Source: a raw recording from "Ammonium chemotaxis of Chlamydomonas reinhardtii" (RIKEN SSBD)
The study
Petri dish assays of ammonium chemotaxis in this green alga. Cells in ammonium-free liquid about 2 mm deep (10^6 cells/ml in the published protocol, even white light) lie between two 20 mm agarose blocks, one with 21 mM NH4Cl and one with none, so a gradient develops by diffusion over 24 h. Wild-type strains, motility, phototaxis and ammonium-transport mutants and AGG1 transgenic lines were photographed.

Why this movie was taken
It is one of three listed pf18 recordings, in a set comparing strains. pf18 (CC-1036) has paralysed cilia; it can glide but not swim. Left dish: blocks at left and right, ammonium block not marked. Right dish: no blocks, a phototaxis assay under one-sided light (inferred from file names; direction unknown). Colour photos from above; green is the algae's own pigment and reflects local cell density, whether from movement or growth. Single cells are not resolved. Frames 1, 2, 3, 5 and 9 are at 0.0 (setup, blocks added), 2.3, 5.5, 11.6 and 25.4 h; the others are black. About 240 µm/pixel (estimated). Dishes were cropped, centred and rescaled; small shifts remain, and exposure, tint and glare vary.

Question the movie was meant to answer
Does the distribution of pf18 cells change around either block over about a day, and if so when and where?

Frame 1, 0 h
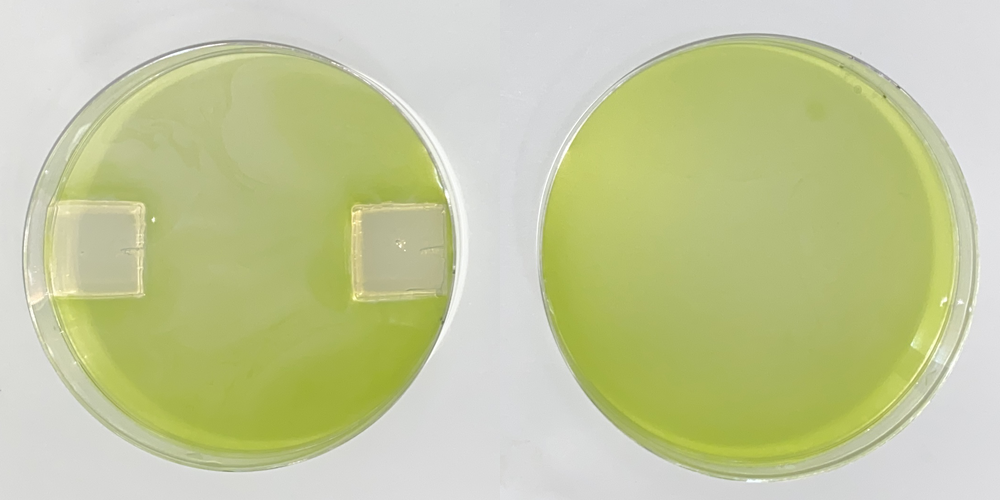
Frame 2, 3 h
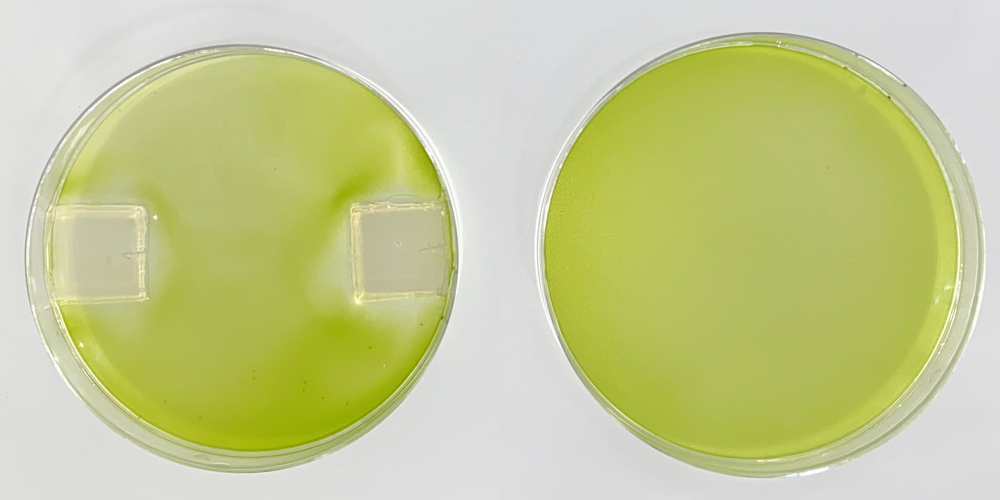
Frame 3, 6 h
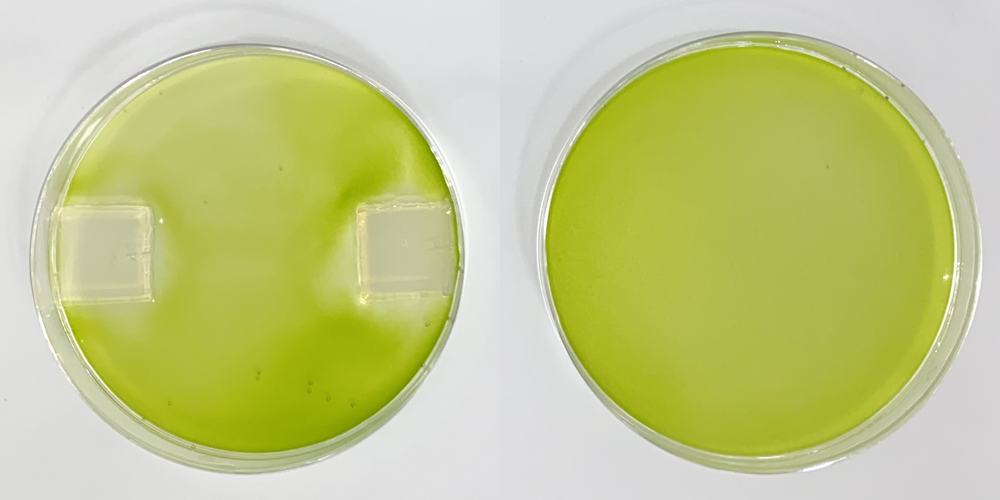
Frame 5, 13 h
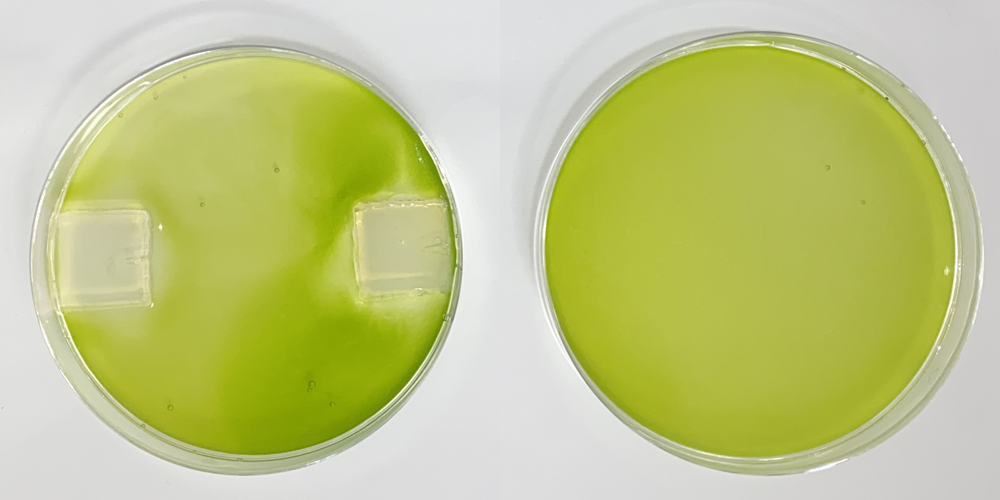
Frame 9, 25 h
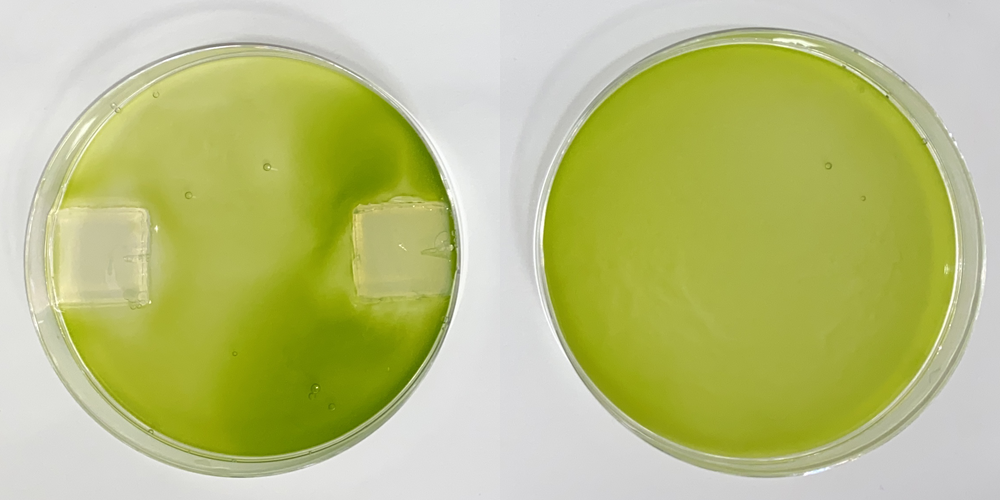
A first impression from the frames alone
The greened region stops at a front that nearly stalls while ammonium should still be spreading. Frames: the right side greens strongly by 11.6 h behind a fairly sharp oblique boundary. It reaches much further along the lower side than the upper, and moves only slightly from 11.6 to 25.4 h while the interior deepens. Knowledge: free diffusion should give a smooth gradient that keeps widening. Inference: cells may take up ammonium fast enough to pin a reaction-diffusion front, so dense cells shield those beyond. Alternatively, early bottom currents laid down both ammonium and cells and fixed the edge. Asymmetry about the block's axis favours a flow contribution; late stalling favours uptake. The two may act together.

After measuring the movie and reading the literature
Algal greening edge nearly stops after twelve hours
In three dishes of algae that cannot swim, the patch that turns greener on one block's side keeps nearly the same outline from about 12 to 24 hours while its inside darkens; the cells using up the ammonium could explain this, but that was not measured, and two dishes of another non-swimming strain did not stall.

The mechanism cannot be tested with these photos, and one comparison went against it: ammonium and flow were not measured, and in 2 of 2 dishes of another paralysed strain, pf14, the lower front kept advancing (0.8 and 1.7 cm in about 12 h). What follows is claimed for three pf18 dishes only.

The observation is real. In 3 of 3 pf18 dishes, 6 of 6 edges, the 20% growth contour moved at most 0.28 cm between about 12 and 24 h, while the inside gained density (main dish, below the block, OD 0.19 to 0.28). The fixed-threshold foot agrees except for one edge in 11_19 (0.46 cm). In the main movie the edge is 1.0-1.3 cm wide and reaches 1.8 cm further on the lower side. It still moved 0.67 cm between 5.5 and 11.6 h, so the stall is late. Lopsidedness is clear in two of three dishes. Cropping and exposure cannot hide a 2 cm advance.

pf18 cannot swim, and mean OD rose in all three dishes, so the greening is mainly net gain of pigment, by division or by richer cells.

Part one, flow: the three lower edges stood 2.7-3.6 cm from the nearest block corner by 5.5-6.9 h, where free diffusion would have brought almost no ammonium four hours earlier; the three upper edges need no flow. A denser lower right at setup may also contribute in the main dish.

Part two, uptake: in a simple model, unconsumed ammonium moves the edge 1.9-2.3 cm in the interval, or 0.8 cm from a very blurred start; consumption at two to four times growth demand gives 0.05-0.4 cm. Cells 1 cm outside the foot barely grew (0.99-1.06). Against this, growth slowed in the interior as well as at the edge in 5 of 6 cases, more at the edge in only two clearly, and in the sixth it accelerated. A general slowdown could therefore hide some spread. The densest dish was not the most tightly pinned.

So the reader's combined explanation is partly supported: flow for the lower outline is likely, uptake for the stall is about even.

The nearest paper, PMC10319813, uses this assay, reports pf18 as chemotaxis-defective and treats the gradient as pure diffusion with no fluid velocity, while noting that cells divide. In the passages read it does not describe this edge; Supplementary Fig. S7 may show it. Depletion by consuming cells is known in theory (PMC12919227). Ammonium maps across the edge, a density series and a soft-agar dish would decide.

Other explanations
1. Dish-wide growth slowdown after about 12 h (light, acetate, division timing) hides further ammonium spread (0.2). For: interior growth slowed in 5 of 6 edges, so a 20% rise outside was hard to reach. Against: growth 1 cm outside was 0.99-1.06 while the interior still gained; 11_19 upper accelerated inside a nearly fixed contour.
2. Continuing circulation or convergent flow holds the edge (0.15). For: clear halos at both blocks; moving pf14 fronts. Not testable in five photos.
3. Early flow alone with a very blurred ammonium edge (0.12). For: model advance falls to 0.8 cm. Against: that still exceeds 0.28 cm.
4. Cell relocation as main cause (0.05). Against: mean dish OD rose in 3 of 3 pf18 dishes (0.093 -> 0.148, 0.052 -> 0.076, 0.044 -> 0.083) with far-side OD nearly flat. More pigment per cell is not separable from division.
5. Photo artefact (0.03). Cropping, rescaling and exposure shift contours by a few px and OD by about 1.2-fold; they could blur a stall of this size by about 0.1 cm but not hide a 2 cm advance in 6 edges. The view from above sums depth, so a moving thin layer of ammonium without growth would be invisible.

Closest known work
PMC10319813 (opened, nearest): same assay and strain, growth on ammonium reported; treats the gradient as pure diffusion. Left as new: the late stall of the greening edge in 3 of 3 pf18 dishes and its lower position beyond free diffusion.
PMC11621555 (opened): same topic, lane assay with pf18 showing reduced response; reports bromophenol blue D of 7.5e-5 cm2/s in a 'flow-free' plate, high from general knowledge (inference); no front.
PMC12919227 (opened, preprint): theory of non-motile cells consuming a diffusing nutrient; same principle, but colony expansion.
PMC13066622 (abstract only): consumption creates nutrient variation in bacterial populations.

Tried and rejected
Own error corrected: the first draft put the 11_22 lower edge 3.5 cm from the block; it is 2.7 cm from the nearest corner. The first draft also cited the edge slowdown from two edges only; all six are now given. Two-block registration: left-block shifts unreliable in other movies (up to 38 px). Automatic block-edge finding failed, corners read by eye. Steepest gradient: too noisy. Half-height recession fits the uptake model but depends on the rim peak, so not used. Upper pf14 contours hit the search limit or went backwards. Model with half-saturation 0.5-1.5 mM and no uptake still advances 1.3-1.55 cm. Searches for convection artefacts, dye diffusion and growth mistaken for chemotaxis found no match; uptake-rate searches gave no usable number.

